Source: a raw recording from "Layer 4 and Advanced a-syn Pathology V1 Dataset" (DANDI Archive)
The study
Alpha-synuclein preformed fibrils, which seed Lewy-like aggregates, were injected into mouse primary visual cortex (V1). Neuronal calcium was then imaged in vivo to follow layer 4 activity 3-6 months after injection and, in another mouse line, activity at an advanced stage of pathology.

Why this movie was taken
It is one of many recordings across mice and ages, not chosen for what it shows. It is a visual stimulation run (DG, read as drifting gratings) in live Scnn1a-Cre:GCaMP8s mouse 1157, 4 months after injection; whether fibrils or control is not stated. Stimulus times are not stored. Two-photon imaging shows GCaMP8s, targeted mainly to layer 4 excitatory neurons; it brightens when they fire and does not label aggregates. Left: fluorescence, fixed contrast. Right: same field, dF/F above each pixel's 30th percentile, black 0% to white +85%; fine speckle is noise, embossed edges are tissue motion. Raw rate 10 Hz; four raw frames averaged per frame (0.4 s), 150 frames, 0-59.6 s, an excerpt (raw frames 767-1366 of 1500). Averaging and smoothing blur fast events. Frames rigidly aligned; bleaching not corrected; scale not recorded; view may be rotated or mirrored.

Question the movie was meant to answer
During a visual stimulation run, which labelled V1 neurons change in calcium, when, how strongly, and how far together?

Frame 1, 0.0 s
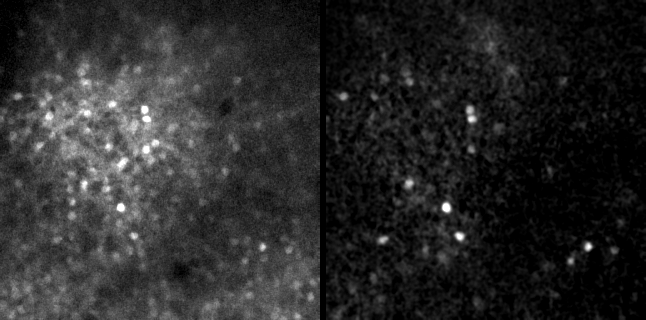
Layer 4 excitatory neurons of V1, the main cortical target of visual input from the thalamus, fill this field as small round somata set in a haze of labelled dendrites and axons. When such a cell spikes, calcium enters through voltage-gated channels and binds GCaMP8s, so its fluorescence rises and then falls as calcium is pumped out. In mouse V1 many of these neurons prefer particular orientations or directions, so a drifting grating should recruit only a subset, while recurrent excitation and local inhibition set how large and how shared the response is. The recording asks whether that recruitment looks normal four months after injection; aggregates are not labelled, and this animal's treatment is unknown.

The excerpt opens mid-run with the network sparsely active. Roughly a dozen somata stand above their own baselines, one reaching the top of the +85% scale and a few others close to it, including a cell in the dimmer tissue far from the densely labelled cluster. Active cells are scattered among many quiet neighbours, and the neuropil between them is barely raised, which argues against a field-wide synchronous event now. Several somata bright in raw fluorescence show little dF/F, so their brightness probably reflects high expression or resting calcium. Whether a grating is on cannot be told.

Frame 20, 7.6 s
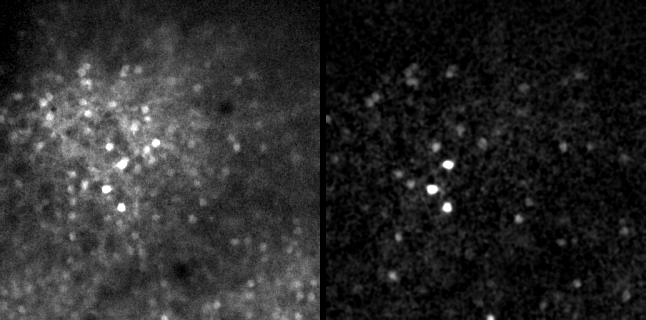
The active set of layer 4 neurons turns over within a few seconds, so activity passes among cells instead of rising across the whole field. In the neighbouring pair of somata that opened the excerpt, one drops within about half a second while the other fades over roughly 4 s; the strong cell in the dimmer tissue declines more slowly still and is weakly raised at 4.8 s. One neuron in the dense cluster is raised from the start, reaches the top of the scale by 2.8 s, stays high to about 6.8 s and is still some 40% above baseline at 7.6 s. GCaMP8s normally decays in under a second or so, so this cell probably kept firing. Another cell there dims and then recovers to the top of the scale, which suggests a second bout of spiking.

New recruitment builds from 4.4 s: two neighbours at the cluster's outer edge and a sparse-tissue soma flare, others follow by 6.4 s, and two previously quiet neurons saturate by 7.2 s beside the reactivated one. A changing grating direction could drive this succession, but so could spontaneous activity or arousal. The diffuse signal lifts by about a tenth at 2.8 s and again from 4 to 6 s as more somata join, so a shared input is plausible, though most cells stay quiet.

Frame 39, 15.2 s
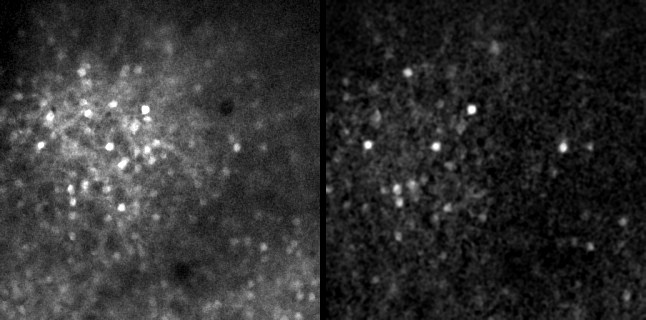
Activity moves to a second set of layer 4 neurons, with a short lull between them. The three neurons that were at the top of the scale do not switch off together: one fades markedly by 10 s, another has weakened by then, and the third stays strong until about 10.4 s and is low by 13.2 s. Seconds-long, staggered declines fit spiking that tapers at each cell's own rate better than simple indicator decay. The field-wide fall from 8.0 to 9.2 s takes more than a tenth of the diffuse signal while the three cells stay bright and fine tissue structure stays sharp, so it is not a loss of focus. A drop in shared neuropil input is plausible, since in layer 2/3 of mouse V1 neuropil responds to moving gratings and fluctuates coherently over at least 200 µm [PMC5519560]; a brightness change cannot be excluded.

As they fade, two neurons in the dimmer tissue rise together by about 10 s. One stays strong through 15.2 s, while its neighbour weakens after 13.2 s. At 14 s two cluster neurons flare and the neuropil around them lifts about twice as much as in the dimmer tissue, suggesting a burst of shared input, perhaps a new grating. By 14.4 s another soma saturates and a small group nearby is bright, while most labelled cells remain near baseline.

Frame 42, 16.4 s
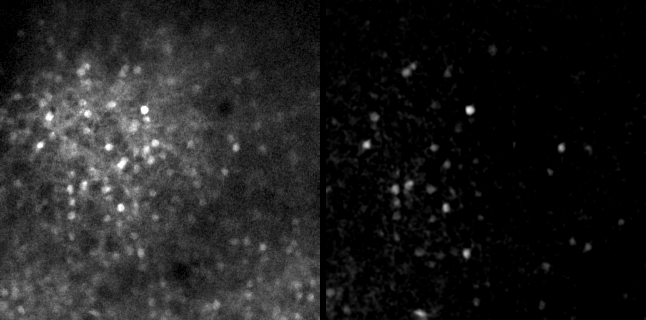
The shared lift is ending while individual layer 4 neurons fade at their own rates and a few others join. One cluster soma that was at the top of the scale at 15.2 s drops sharply by 15.6 s and is faint by 16.0 s. This is fast enough for GCaMP8s decay after a burst that stopped. Its neighbour stays strong through 16.4 s, which suggests continued spiking, while a third cluster cell and the one in the dimmer tissue decline more slowly.

Meanwhile one soma strengthens to about 16.0 s and then eases slightly, and another lower in the cluster, barely raised at 15.6 s, is clearly active by 16.0 s. This staggered exchange fits neurons with different tuning or response timing, though spontaneous activity remains possible.

The neuropil falls steadily from 15.2 s and is lost from the panel by 16.4 s. Cell-poor tissue darkens too, but it carries labelled neurites and out-of-focus haze, so that alone does not make the change non-neural. Tissue structure stays sharp, which argues against a focus shift; withdrawal of shared input is plausible, and the falling haze lowers the apparent level of weaker cells.

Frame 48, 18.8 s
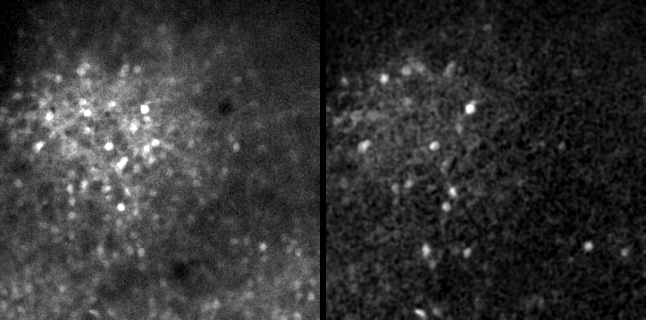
Layer 4 activity passes through another lull and then recruits a partly new set of neurons. Cells active at 16.4 s fade through 17.2 s. The diffuse signal across the whole field bottoms out at 16.8–17.2 s, about 8 s after the previous fall, and returns within a single frame at 17.6 s with the tissue still in focus. A return of shared drive to the neuropil is plausible, although a brightness change remains possible.

The recovery is selective. By 18.0 s a previously quiet soma low in the cluster flares, as does a neuron in the sparse tissue. By 18.4 s a mid-cluster cell is strong and a second sparse-tissue cell joins, and at 18.8 s another soma at the cluster's edge brightens. Meanwhile the long-active cell, which had dimmed by 18.0 s, returns to the top of the scale, suggesting renewed spiking, while the formerly strong cell in the dimmer tissue stays low.

Such staggered recruitment across the field fits shared drive, perhaps a new grating, reaching differently tuned cells; arousal could do the same. At 18.8 s neuropil in the cluster is raised more than twice as much as elsewhere, which a uniform brightness change would not produce, although smeared somata and streaks suggest tissue motion contributes.

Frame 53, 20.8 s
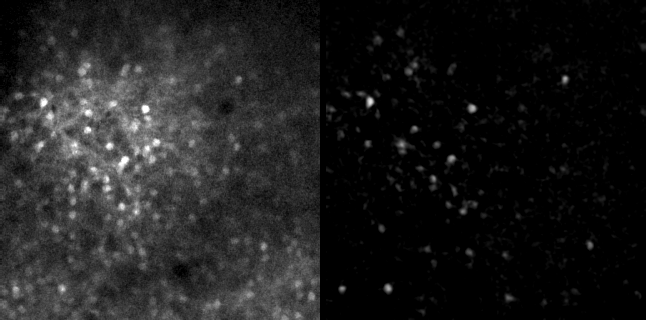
Layer 4 activity passes to another scattered set of neurons, switching on in sequence while the previous set declines. At 19.2 s a soma in the sparsely labelled tissue below the cluster flares, and another between it and the cluster begins to rise. At 19.6 s a cell at the cluster's edge jumps from near baseline to the top of the scale within one frame, as a burst of spikes would produce. A neuron far across the dimmer tissue follows, becoming strong by 20.0 s. The edge cell stays high through 20.4 s, which implies continued firing, while the long-active neuron has dropped by 19.2–19.6 s, so its renewed bout was brief.

At 20.4 s several mid-cluster somata rise modestly together, bringing the number clearly active to about twenty, the most so far. This distributed recruitment fits shared visual drive reaching differently tuned cells, but spontaneous activity could also stagger it. The diffuse signal, highest at 19.2 s, falls abruptly at 20.8 s, about 4 s after its last fall began. The tissue stays sharp, so focus is unlikely to be the cause; shared drive may be ending, while the strongest cells still stand out.

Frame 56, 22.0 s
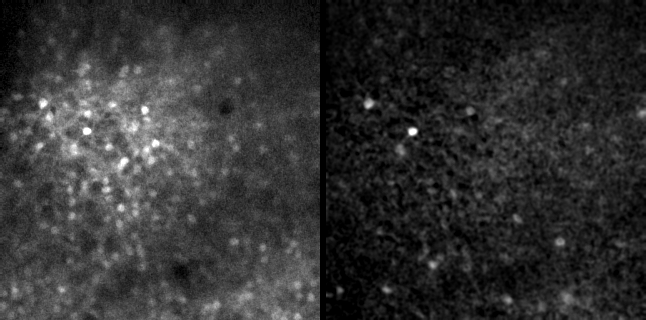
The layer 4 network changes over again. One mid-cluster neuron, barely above baseline through 21.2 s, begins to rise at 21.6 s and reaches the top of the scale by 22.0 s; its raw fluorescence brightens too, so a burst of spikes is the likely cause. A cell at the cluster's outer edge stays active throughout, which implies continued firing. Meanwhile the cell on the opposite flank of the cluster dims to 21.6 s and the far neuron in the dimmer tissue declines, even as the background rises, so their fading is probably genuine. In the sparse tissue, one soma is weaker while a neighbour emerges at 21.6 s and strengthens, its ring shape consistent with GCaMP8s excluded from the nucleus.

The diffuse signal bottoms out at 21.2 s and then climbs, first in the dimmer and sparsely labelled tissue at 21.6 s and, by 22.0 s, to a similar height in the dense cluster. Regions recovering at different times, with structure still sharp, are hard to explain by focus or by one uniform brightness change. Returning shared input to the neuropil is plausible.

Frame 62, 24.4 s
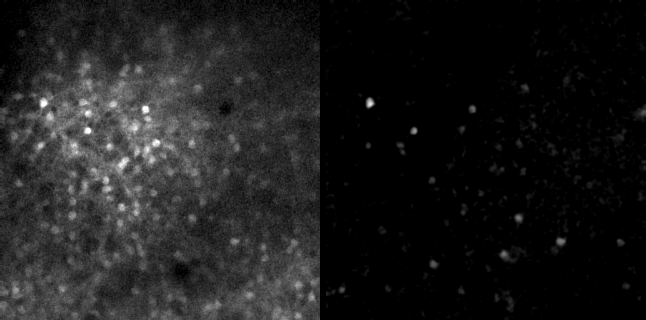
Layer 4 activity now persists more than it turns over: two cluster neurons stay strongly active but follow separate courses. The mid-cluster cell that flared at 22.0 s stays at the top of the scale through 23.6 s, implying continued firing, then roughly halves in each of the next two frames, close to what indicator decay would give once spiking stops. The outer-edge cell strengthens to its peak by 23.2 s and stays high at 24.0 s. A small soma just below the mid-cluster cell flares at 22.4 s and then weakens.

Around 22.8–23.2 s, cluster neuropil lifts along with several weakly active somata, and the dense cluster now rises at least as much as the tissue around it, so shared input is plausible, although streaking suggests tissue motion contributes. In sparse tissue, neurons peak at 23.2 s and another strengthens by 24.0 s.

The abrupt darkening at 24.4 s spans the field and follows those at about 17 and 21 s at near-4-s spacing. The tissue stays in focus each time. A repeating loss of shared drive, perhaps the gap between gratings, would fit; a cyclic brightness change is the main alternative.

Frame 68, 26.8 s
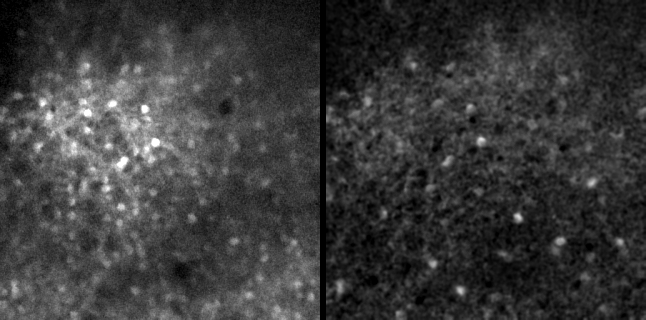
Layer 4 activity is handed over again: the longest-firing cluster neurons stop while others start one after another. The outer-edge cell stays at or near the top of the scale through 25.2 s, then falls to a faint signal by 26.0 s, fast enough for indicator decay once sustained firing ends. The diffuse signal has recovered as it falls, so the loss is probably genuine. The second strong cluster cell stays weak.

A soma at the cluster's far margin appears at 25.6 s, peaks at 26.0 s and weakens. As it does so, a neuron on the opposite flank goes from barely raised to strong by 26.4 s, brightening in raw fluorescence too, which suggests a spike burst. A cell below that flank strengthens by 25.6 s and stays high, implying continued firing, and a sparse-tissue soma joins late.

At 26.8 s the diffuse signal makes its largest rise so far, in the dense cluster and the dimmer tissue alike, and several somata begin to rise with it. Shared input to the neuropil is plausible. Dark flanks beside somata show that tissue motion also contributes, so small soma signals in this frame are uncertain.

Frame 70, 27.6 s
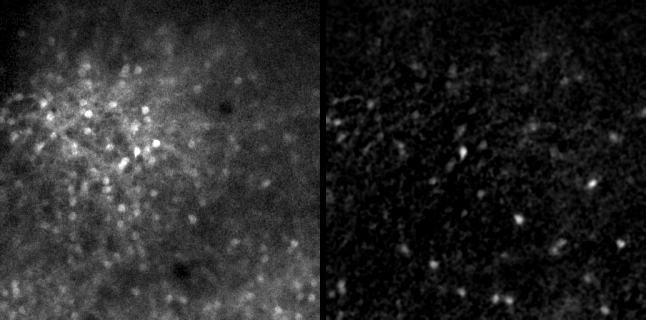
Layer 4 neurons across the field fire together about as broadly as at any earlier moment, and most then stop. About twenty somata stand clearly above their surroundings at 27.2 s, against about a dozen at 26.8 s. At least six in the sparse tissue, faint or modest a frame before, become strong at once, and a far-margin soma peaks with them. Within the dense cluster, a soma indistinguishable from its surroundings at 26.8 s becomes strong by 27.2 s and stays so at 27.6 s, bright in raw fluorescence too, so a spike burst is likelier than motion. Its neighbour, the cluster's strongest responder at 26.8 s, fades by 27.2 s.

By 27.6 s most of the sparse-tissue cells have fallen to about half, as a short burst followed by indicator decay would give. The cell below the cluster and one farther out stay comparatively strong, implying continued spiking, and an adjacent sparse-tissue pair persists at a lower level.

The diffuse signal crests with this recruitment and falls sharply at 27.6 s. The coincidence favours a brief shared drive, perhaps visual, over inhibition or a focus shift, although streaks in both frames show that tissue motion adds to it.

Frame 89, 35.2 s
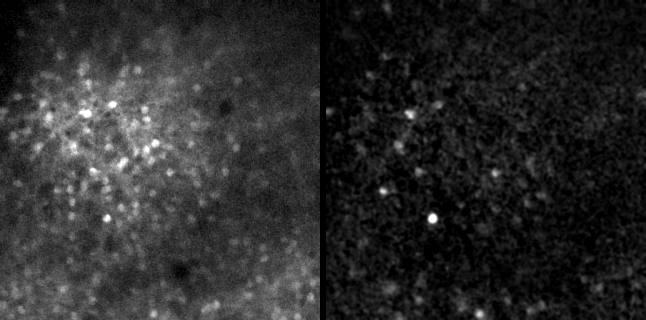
Layer 4 activity shifts from the sparse tissue back into the dense cluster. From 28.0 s nearly the whole dF/F signal sinks to a low at 29.2 s, about 4 s after the previous trough, cell-poor tissue included. Fine tissue structure stays as sharp as before, so focus is not the cause; a pause in shared drive is plausible. The far neuron in the dimmer tissue and the cell below the cluster reappear afterward. The latter rebounds strongly by 30.8–31.2 s as the field brightens, so continued firing through the dip or renewed spiking are both possible, and both cells then fade.

A sparse-tissue group peaks around 31.2–32.0 s. By 32.8 s three separated cluster neurons flare: one mid-cluster, two toward the margins. They weaken by 34.0 s, but another soma low in the cluster, quiet at 32.4 s, saturates by 33.2–33.6 s. It stays there through 35.2 s, bright in raw fluorescence too, implying sustained spiking while new neighbours join more modestly.

Cluster neuropil at 34.0 s is raised while the dimmer tissue is dark, a pattern a uniform brightness shift would not produce. Local shared input is plausible, perhaps from a new grating.

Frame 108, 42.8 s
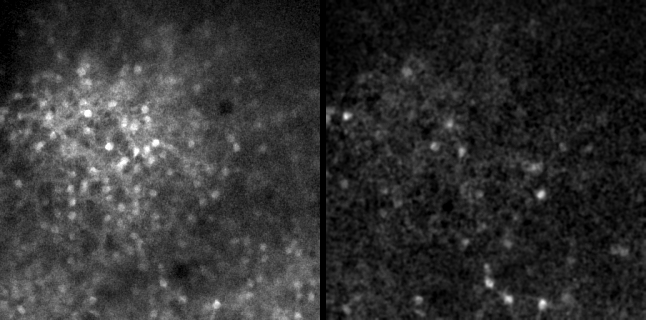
The layer 4 network runs down into a real lull, then recruits a new, widely spread set of neurons within about a second. The low-cluster soma that saturated stays at the top through 36.0 s, is still strong at 36.4 s, weak by 39.2 s and lost by about 41 s. That is far slower than GCaMP8s decay, so its spiking probably tapered. Its neighbours fade sooner. Field-wide troughs at 36.4–37.2 and 40.0–41.2 s, again about 4 s apart, lower every cell's apparent level; the tissue stays sharp through both, so a withdrawal of shared drive is a better reading than a focus shift. At 41.6 s the background jumps back in one frame, yet almost no soma stands out.

Between 42.0 and 42.8 s three mid-cluster neurons, cells in the dimmer tissue and a row in the sparse tissue rise, several in raw fluorescence too. A far-margin soma active at 39.2 s fires again. Faint threads along the row may be active neurites, but do not establish connections. The diffuse signal returns first and the somata follow, an order that fits shared drive, perhaps a new grating, bringing tuned cells to threshold; arousal could also produce it.

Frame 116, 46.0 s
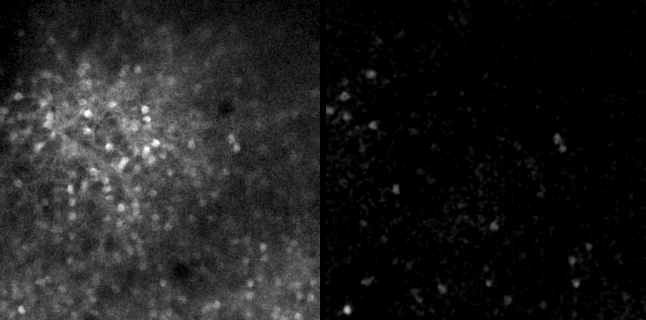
The neurons recruited together at 42.8 s stop at different times, so whatever started them jointly did not hold them for equally long. The three mid-cluster cells are still raised at 43.2 s but nearly gone by 44.0–44.4 s, brief enough for a short burst plus indicator decay. The sparse-tissue row and the strong cell in the dimmer tissue decline over two to three seconds, implying spiking that tapers.

Meanwhile a soma at the opposite end of the sparse tissue rises from 43.2 s, saturates by 44.0 s and stays high through 45.6 s, bright in raw fluorescence too, so it probably fires throughout. A cell in the dimmer tissue climbs more slowly to a peak near 44.8 s. Its immediate neighbour joins by 45.6 s and then matches or exceeds it, a staggered pairing that could reflect different tuning or timing.

By 45.6 s a few cluster-margin cells are modestly active. The diffuse signal declines from 45.2 s to 46.0 s without loss of sharpness, so fading shared input may accompany the quiet mid-cluster; the lower haze also makes its cells look weaker.

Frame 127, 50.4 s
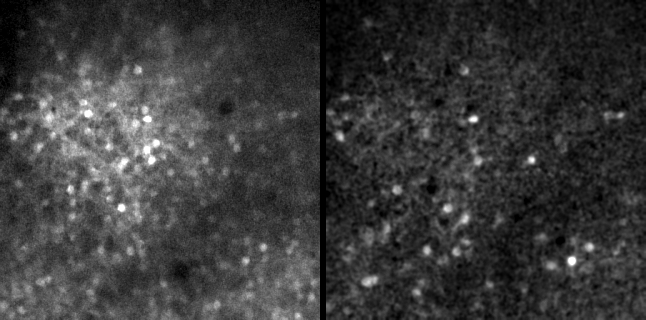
The layer 4 network passes through another lull, then recruits neurons one after another into a scattered, partly new set. The cells active at 46.0 s fade by 48 s, including the paired neurons in the dimmer tissue. The near-total blackout at 46.8 s spans the field with structure still sharp, so shared drive may have dropped; a brightness change cannot be excluded, focus loss can. One soma just below the cluster saturates by 47.6 s while almost everything else stays quiet, and weakens only by 49.2–49.6 s, which implies spiking over more than a second.

By 48.8 s a mid-cluster neuron and two neighbours in the sparse tissue join. The first, and one of the two neighbours, strengthen and hold through 50.4 s, so they probably keep firing. A pair at the far edge of the dimmer tissue follows by 49.6 s, and a cell beyond the cluster's margin flares by 50.4 s.

Recruitment keeps growing: about fourteen somata are clearly active at 49.6 s and about twenty at 50.4 s, when the diffuse signal reaches its highest level of this interval in every region. A shared drive, perhaps visual, would lift both. Dark patches near somata leave a contribution from tissue motion.

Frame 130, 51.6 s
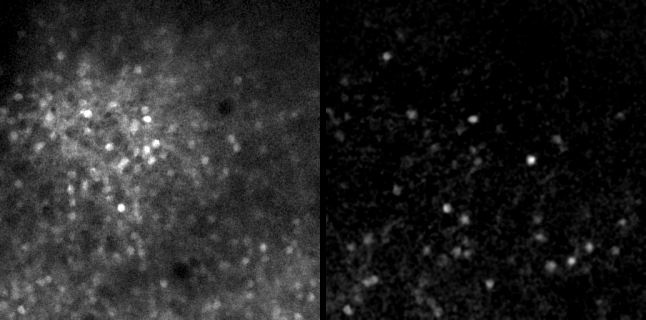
The layer 4 network mostly keeps its scattered active set, while individual neurons restart, join or drop out. The cell beyond the cluster's margin weakens at 50.8 s, then climbs to the top of the scale by 51.6 s while the field around it darkens, so a second bout of spiking is likely. The strong mid-cluster neuron holds through 51.2 s and then dims. A soma at the cluster's outer edge, faint at 50.4 s, rises to a peak at 51.2 s, and a cell inside the cluster brightens with it.

The far pair in the dimmer tissue is nearly gone by 51.2 s, consistent with a short burst. In the sparse-tissue row, the strongest neuron declines gradually while its neighbours stay raised, suggesting that its firing tapers independently.

The diffuse signal falls first in the dimmer tissue and by 51.6 s nearly everywhere, while the tissue stays sharp. Such regional staggering does not suit a focus shift or a uniform brightness change, so shared input may be receding area by area; the lower haze also makes weak cells look weaker.

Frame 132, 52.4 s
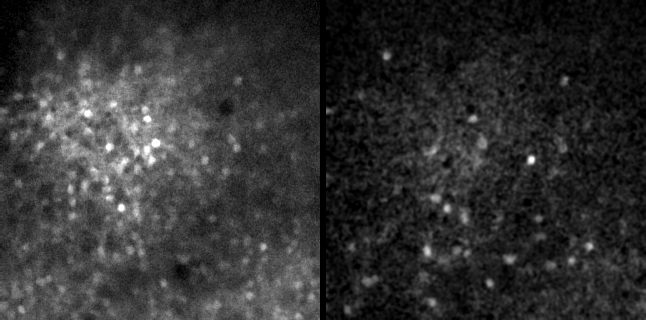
The layer 4 network stays in a sparse, persistent state, with one neuron firing on while a few others join. The cell beyond the cluster's margin remains at the top of the scale through 52.4 s. Indicator decay would have dimmed it by now, so its second bout probably continues as sustained spiking. A soma low in the cluster also stays raised, while the upper-cluster neuron holds to 52.0 s and then weakens, as does the neighbouring cell low in the cluster.

In the sparse-tissue row, one cell declines while its neighbour briefly strengthens at 52.0 s, again suggesting separate time courses. By 52.4 s a faint soma below the cluster becomes strong, and others emerge beside the low-cluster soma and in the dimmer tissue, perhaps through new shared drive.

The diffuse signal returns at 52.4 s across the field, most in the cluster, with the tissue still in focus, so shared input could contribute. Dark spots beside somata leave some tissue motion possible, making the weaker onsets uncertain.

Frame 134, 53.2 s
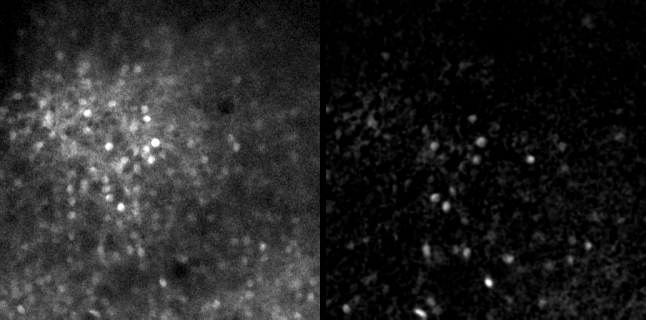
The layer 4 network hands its strongest activity from the cluster's margin to the sparse tissue while several cluster neurons stay moderately active. One sparse-tissue soma, modest at 52.4 s, strengthens steadily and saturates by 53.2 s. Another, at the field's edge, emerges at 52.8 s and becomes equally strong. Both brighten in raw fluorescence as the background falls, so new spiking is likely. The cell beyond the cluster's margin has dimmed by 53.2 s, so its sustained bout is probably tapering.

Three mid-cluster somata, blurred or indistinct at 52.4 s, are resolved by 52.8 s and persist as the neuropil lift vanishes, which makes genuine firing likelier than the earlier uncertainty allowed. The low-cluster pair also holds, its weaker member catching up with its neighbour. Shared grating drive or spontaneous activity could explain this mixture.

The diffuse signal drops throughout the field at 53.2 s without clear loss of sharpness, so it is not obviously a focus shift. Whether neuropil input or brightness fell, the lower haze exaggerates the loss of two faint cells in the dimmer tissue.

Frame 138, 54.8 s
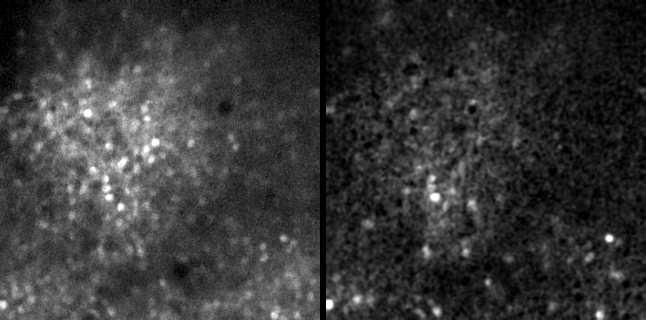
The layer 4 network replaces the set active at 53.2 s with neurons recruited almost together at widely separated sites. The three mid-cluster cells fade by 54.0 s, and the two strong sparse-tissue somata decline over about a second, consistent with spiking that stops or tapers. New sparse-tissue neurons, at most modest at 54.0 s, reach or approach the top of the scale by 54.4 s in two groups on opposite sides of the field. Several hold through 54.8 s, so continued firing is likely. One upper-cluster soma flares at 54.4 s and has dropped by about a third a frame later, as a short burst would.

The stronger low-cluster neuron rises at 53.6 s, dims, then saturates at 54.8 s as neighbours just above it join, suggesting renewed spiking. Neuropil around them rises while dimmer tissue changes little, so local shared input is plausible, perhaps grating-driven. Streaks and dark spots beside somata mean motion contributes too.

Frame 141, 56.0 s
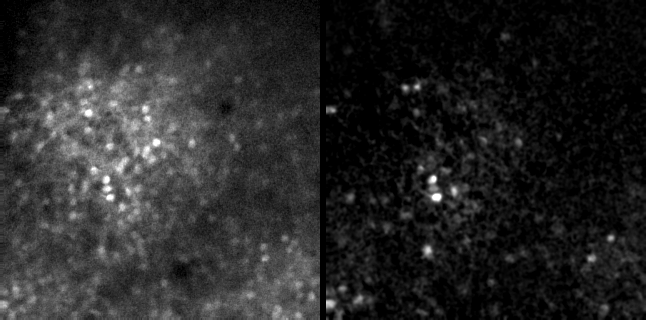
Layer 4 activity concentrates in a compact group low in the cluster as the sparse-tissue response subsides. The already saturated low-cluster neuron is joined by the two somata just above it, and all three are near the top of the scale by 55.2 s. They stay there through 55.6 s as the surrounding neuropil lift fades, and they are bright in raw fluorescence, so spiking is likelier than motion. The middle cell drops by 56.0 s, fast enough for indicator decay, while its two neighbours probably keep firing. Shared input or similar tuning could recruit such a trio, though signal spilling between touching cells may exaggerate their synchrony.

An upper-cluster pair starts unevenly, one flaring at 55.2 s and the other matching it by 56.0 s. A soma below the cluster, faint at 55.6 s, strengthens as the background falls, suggesting renewed spiking. Most strong sparse-tissue cells decline, but the darkening reaches cell-poor tissue, so focus or brightness may exaggerate their loss.

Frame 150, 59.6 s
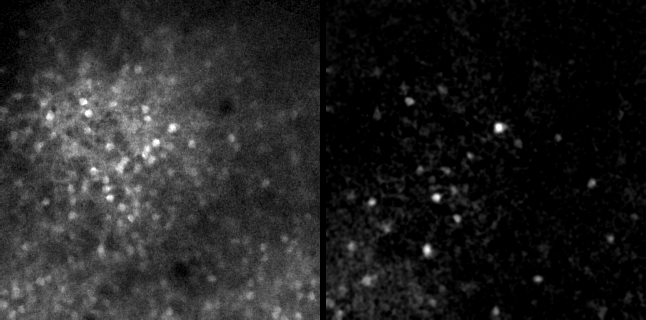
The layer 4 network ends the excerpt with a few long-firing neurons and a slow recruitment of others across the field. The low-cluster trio breaks up: the top cell, still strong at 56.0 s, is faint by 56.8 s, fast enough for indicator decay, while the lowest stays saturated to about 58.0 s, weakens to 58.8 s and partly recovers. That separation shows their joint response was not mainly signal spill. The soma below the cluster stays strong, with a partial dip at 57.6 s, implying sustained or repeated firing.

A neuron on the cluster's flank, barely visible at 56.8 s, climbs to strong by 58.4 s and saturates by 59.6 s, brightening in raw fluorescence too. Spiking that builds over seconds is likelier than one burst. An upper-cluster soma flares at 59.2 s. Shared grating drive or spontaneous activity could explain these staggered onsets.

Unlike the earlier darkenings, those at 56.8 and 58.8–59.2 s come with altered tissue structure, and sharpness is already changing in the broad lift at 58.4 s, so motion or a focal shift contributes here. No burst has engaged most labelled cells; activity has instead waxed and waned across the field in small, changing groups. Without stimulus times or treatment, this cannot be called normal or pathological.

